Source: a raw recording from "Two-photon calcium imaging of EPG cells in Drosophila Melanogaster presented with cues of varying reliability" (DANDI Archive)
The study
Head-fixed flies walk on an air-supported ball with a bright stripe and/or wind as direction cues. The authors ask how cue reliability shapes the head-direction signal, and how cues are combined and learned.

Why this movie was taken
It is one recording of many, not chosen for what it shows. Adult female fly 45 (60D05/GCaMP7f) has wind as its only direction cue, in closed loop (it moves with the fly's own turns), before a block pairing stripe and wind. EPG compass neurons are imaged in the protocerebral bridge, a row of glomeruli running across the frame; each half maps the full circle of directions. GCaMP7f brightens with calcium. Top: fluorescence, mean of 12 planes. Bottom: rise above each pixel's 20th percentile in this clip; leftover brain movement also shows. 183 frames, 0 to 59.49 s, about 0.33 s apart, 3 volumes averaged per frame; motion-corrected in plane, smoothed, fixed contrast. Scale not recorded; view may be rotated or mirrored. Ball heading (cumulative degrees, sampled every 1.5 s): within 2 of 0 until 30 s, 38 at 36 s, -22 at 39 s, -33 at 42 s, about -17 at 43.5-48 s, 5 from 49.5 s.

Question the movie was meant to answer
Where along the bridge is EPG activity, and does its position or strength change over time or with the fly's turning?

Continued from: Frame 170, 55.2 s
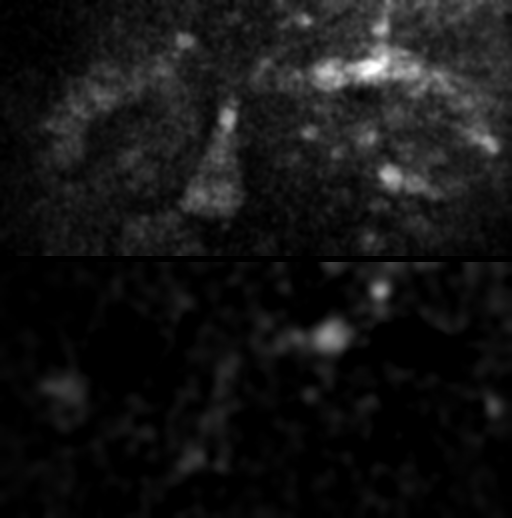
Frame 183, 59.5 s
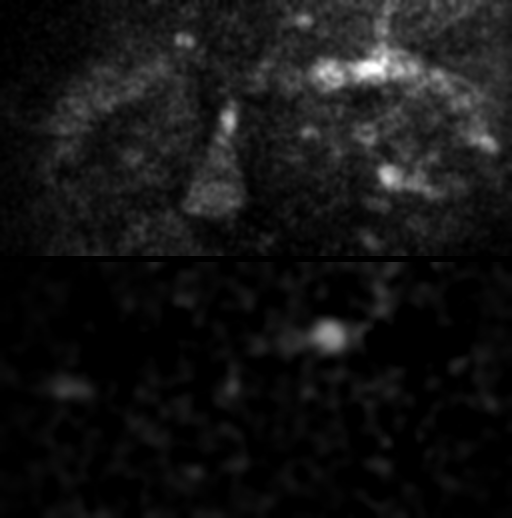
The compass ends the recording on its new heading, with the EPG bump still flickering in strength. In the brighter half, the inner glomerulus regains calcium by 55.9 s, so the fade I described at 55.2 s did not continue. It weakens at 57.5 s, recovers by 58.2 s, nearly loses its rise at 58.8 s and is back in the same place by 59.5 s. The dimmer copy stays weak near its outer end, fades around 58.2 to 58.8 s and partly returns.

As in the early collapses, shared drive probably drops briefly, while residual activity or wind input restores the bump. The process above the bridge changes shape as the bump dims, so a depth shift may exaggerate these dips. It cannot explain the new position, however: the labelled structures below the bridge, which changed while the fly turned, have regained nearly the appearance they had in the still period, while the bump remains displaced.

Ball heading stays at 5 degrees, near its value in the still period, yet the old-heading glomeruli remain silent. The changed offset has thus lasted about ten seconds after the last sampled turn. Wind alone appears to be a weak anchor here, though one clip cannot show whether the old mapping would return.

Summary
EPG neurons carry the fly's heading as a bump of activity, copied into both halves of the protocerebral bridge. From other work, recurrent excitation and broad inhibition keep one bump, PEN neurons shift it during turns (PMC5440168), and ring neurons anchor it to cues, here wind. From 0 to 30 s, with ball heading near zero, the bump stayed around the same glomeruli while its strength and width fluctuated; it nearly vanished at about 5-6 s, dipped for single samples at 11.1 and 16.7 s and faded at 24.5 s, each time returning in place. At 30.4 s both copies slid along the bridge, and by 31.1 s both had collapsed. They re-formed at 31.7-32.0 s two to three glomeruli away, although the ball had turned only 6 to 13 degrees, and were strong by 35.6 s. As the ball then went from 38 to -33 and back to 5 degrees, activity moved outward and back in the brighter half, with matching shifts in the other. It held steady at 48.7-50.7 s, then weakened and narrowed, flickering in the new place until 59.5 s. Shifts in drive or inhibition probably caused the strength changes.

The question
The movie largely answers this. EPG activity began near the middle of both halves (0.0 s), and ended near the outer end of the dimmer half and in an inner glomerulus of the brighter half (59.5 s). Position and strength both changed: the bump vanished at 31.1 s, had moved by 32.0 s, and was strong at 47.1 s. After the collapse, position followed turning: over 34.5-51 s the centre of activity correlated with ball heading at about -0.93 in the brighter half and -0.98 in the dimmer one (12 samples), and the match was lost when the traces were offset by 3 s. The shifts were larger than the turns, and the jump near 31-32 s was far too large for the turn beside it. In another fly, with stripe and wind together, the bump moved the same way along the bridge for a given turn and about as far as the ball. Sparse ball samples, two active sites at 39-44 s and brain movement limit precision.

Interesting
First, the bump survived several brief losses but re-formed elsewhere after the collapse at 31.1 s, when the fly began to turn. Weak activity could allow the compass to be reset. I am fairly sure of the sequence, unsure of the cause. Comparing many collapses with simultaneous walking speed, and silencing PEN neurons, would test it.

Second, the bump occupied different glomeruli at 49.5-59.5 s than at 0-30 s despite similar ball headings, so its offset changed, apparently in one step at the collapse, and turns were then followed from the new place. Structures below the bridge had regained nearly their early appearance by the end, so a depth shift does not explain this. Wind may anchor this compass weakly, or wind-to-EPG synapses may have been relearned. I am fairly sure of the change, but one clip cannot separate these causes. Longer recordings with wind off, on and rotated would.

Third, from 38.6 to 48.4 s activity alternated between the inner glomerulus and outer ones, sometimes with a dip between, and moved farther than the ball turned. Two headings may have competed, or a fast sweep was blurred by GCaMP7f decay. I am unsure which; faster ellipsoid body imaging with a calcium-independent reference fluorophore, and perturbing Delta7 neurons, could tell.

